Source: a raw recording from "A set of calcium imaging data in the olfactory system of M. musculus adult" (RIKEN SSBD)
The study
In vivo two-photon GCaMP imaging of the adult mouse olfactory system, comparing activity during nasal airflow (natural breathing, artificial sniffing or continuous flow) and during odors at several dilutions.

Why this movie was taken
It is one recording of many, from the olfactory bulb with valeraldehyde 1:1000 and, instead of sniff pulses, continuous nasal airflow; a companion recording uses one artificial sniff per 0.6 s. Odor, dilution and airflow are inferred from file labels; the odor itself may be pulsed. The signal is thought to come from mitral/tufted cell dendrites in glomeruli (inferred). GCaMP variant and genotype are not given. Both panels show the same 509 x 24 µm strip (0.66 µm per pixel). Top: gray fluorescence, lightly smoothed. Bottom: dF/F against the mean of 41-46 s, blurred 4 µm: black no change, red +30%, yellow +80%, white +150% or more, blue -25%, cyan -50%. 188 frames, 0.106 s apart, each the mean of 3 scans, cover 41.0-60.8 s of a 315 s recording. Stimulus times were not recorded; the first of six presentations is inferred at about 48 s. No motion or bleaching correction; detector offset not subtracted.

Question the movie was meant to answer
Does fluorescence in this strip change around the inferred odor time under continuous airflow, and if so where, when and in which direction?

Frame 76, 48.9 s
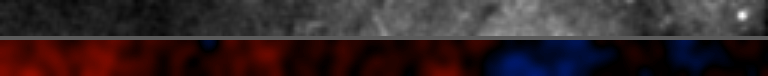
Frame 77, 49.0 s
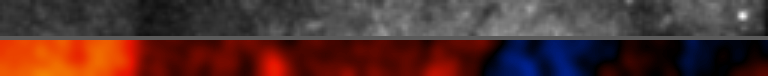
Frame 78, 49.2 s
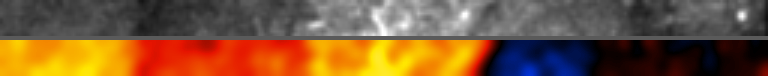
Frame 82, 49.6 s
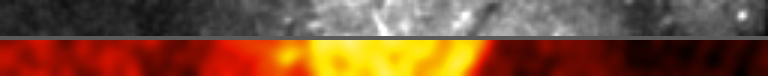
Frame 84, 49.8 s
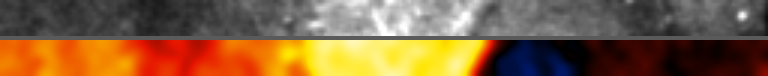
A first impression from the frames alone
Paired bursts about half a second apart in several glomeruli despite continuous nasal flow. Frames: the end glomerulus and bright neuropil peak near 49.2-49.4 s and again near 49.8-49.9 s. The broad glomerulus makes its own pair near 50.4 and 50.8-51.0 s, after a small forerunner at 49.6 s, while its neighbours are silent during the second of these. Established: external tufted cells can burst intrinsically and follow patterned input (PMC13116878). Inference: the interval is close to the companion recording's 0.6 s sniff period, yet nothing here imposes that period, so a tempo may be released by stimulus onset and gated separately in each glomerulus. Pulsed odor delivery or residual airflow pulsation is the main ordinary explanation.

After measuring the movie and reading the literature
Paired odor bursts match externally timed odor pulses
Under steady nasal airflow several glomeruli lit up twice about 0.6 s apart, but one companion recording with artificial sniffs shows nearly the same two bursts at nearly the same moments, so the pair was probably set by how the odor was delivered, although no record of the delivery exists to prove it.

What drives the pair could not be tested directly: there is no valve, concentration or pressure trace, and only one of six presentations per condition is available.

During continuous nasal airflow, valeraldehyde evokes two bursts on the left of the strip. The left-end glomerulus reaches about 67% at 49.27 s, falls to about 20%, and returns to 59% at 49.90 s; the bright neuropil goes 123%, 76%, 124%. Both recordings show exactly two peaks in 23 of 24 bins, which share tissue and amount to about four regions. Motion, saturation and repeated frames do not explain this, and averaging three scans cannot create peaks 0.6 s apart.

The proposed meaning, a tempo released at odor onset, is not supported by the companion recording with 0.6 s artificial sniffs. It has the same pair: first peaks within 0.035 s and second peaks within 0.105 s. Responses correlate at 0.97-0.99 while baselines do not, so these are separate recordings. The glomeruli start staggered by 0.10 s but reach the second peak within 0.03 s of each other, as a common second event would predict. The right-hand region, which follows sniffs in the companion, shows no extra 1.67 Hz signal in the odor window under continuous flow. The best account is an odor delivered as two pulses in both conditions, about 80% likely. A pressure pulse at the same moment is the closest rival.

Several measurements pull the other way. The second peak is later under continuous flow by 0.056 s and the interval longer in 21 of 23 bins. Troughs are shallower in four of four regions. A weak 1.67 Hz component appears in the bright neuropil after the odor, and two small later peaks there reach 2.6 and 3.2 SD. A shared onset alone would also align a reset rhythm. These leave the intrinsic idea alive at about 7%.

The broad glomerulus does not clearly make its own pair. It dips and then rises after each of the two events, at 49.59 s and 50.2-50.4 s, as in the companion. Its last bump, 50.86-50.96 s, is matched by 16 of 37 spontaneous peaks, and a coincidence of timing has a 22% chance.

The probable source, Iwata and colleagues 2017, could not be read. The nearest opened paper shows mitral/tufted cells following odor pulses with airflow held constant (PMC9145232), and continuous deodorized airflow gave no slow rhythm in the rat bulb (PMC3027679). This strip adds an example of probable stimulus following, and nothing new is claimed.

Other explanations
1. Onset-triggered tempo within the bulb (first reader), about 7%.
For: external tufted cells burst at theta frequency (by citation in PMC13116878); the second peak is slightly later without sniffs.
Against: it must match the companion's second peak to about 0.1 s, align across glomeruli better at the second beat than the first, and stop. In the left, 140-240 and 265-300 px ROIs no peak of 3 SD follows from 50.1 to 52.6 s.

2. Airflow or pressure pulsation in the odor window, with or without odor pulses, about 12%.
For: switching an odor valve may perturb flow; a pressure pulse cannot be told from an odor pulse here.
Against: the sniff-sensitive right-hand region shows no 1.67 Hz increase in that window (0.016). A perturbation too small for that region is not excluded.

3. Mislabelled file, motion, saturation or splicing, about 1% together.
Against: checks.

4. Separate gating of the broad glomerulus.
Simpler: a dip then a delayed rise after each of the same two events; the companion peaks at 49.59, 50.22 and 50.86 s. The last bump stays ambiguous, since the companion's own sniff rhythm falls at 50.9 s.

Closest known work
Nearest opened: PMC9145232 (passages). Same: mouse mitral/tufted cells follow imposed 2-20 Hz odor pulses while valves hold airflow constant, and couple more to pulsed than to constant odor in about half of pairs. Differs: naturally breathing mice, electrophysiology, no glomerular imaging. What is left as new: nothing beyond this strip's example.

PMC3027679 (opened, passages). Continuous deodorized flow at 200-800 ml/min induced no slow LFP rhythm in 27 trials, three rats. Differs: rat, no odor in that test.

PMC13116878 (opened). Supports external tufted bursting by citation only; shows no onset-released pairs.

PMC6597857 (opened, passages). Artificial inhalation with GCaMP; inhalation-linked suppression in 9% of mitral and 2% of superficial tufted responses. No continuous-flow pair in the passages read.

PMC13330860 (opened, passages). Human sniff initiation elicits and aligns bulb theta; no paired glomerular bursts in the passages read.

PMC8127944 (abstract only). Plume dynamics shape mitral/tufted activity.

Iwata et al. 2017 (not opened): probable source.

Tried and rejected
Rejected: sniff rhythm of companion size in the continuous file; sniff-like flow in the odor window, tested in the right-hand region; motion, saturation, repeated frames; shared data between files; a distinct second burst in the broad glomerulus. Corrected from the first version: second peaks match within about 0.1 s, not 0.06 s. Could not test: other five presentations, other dilutions, stimulus traces, axon terminals.

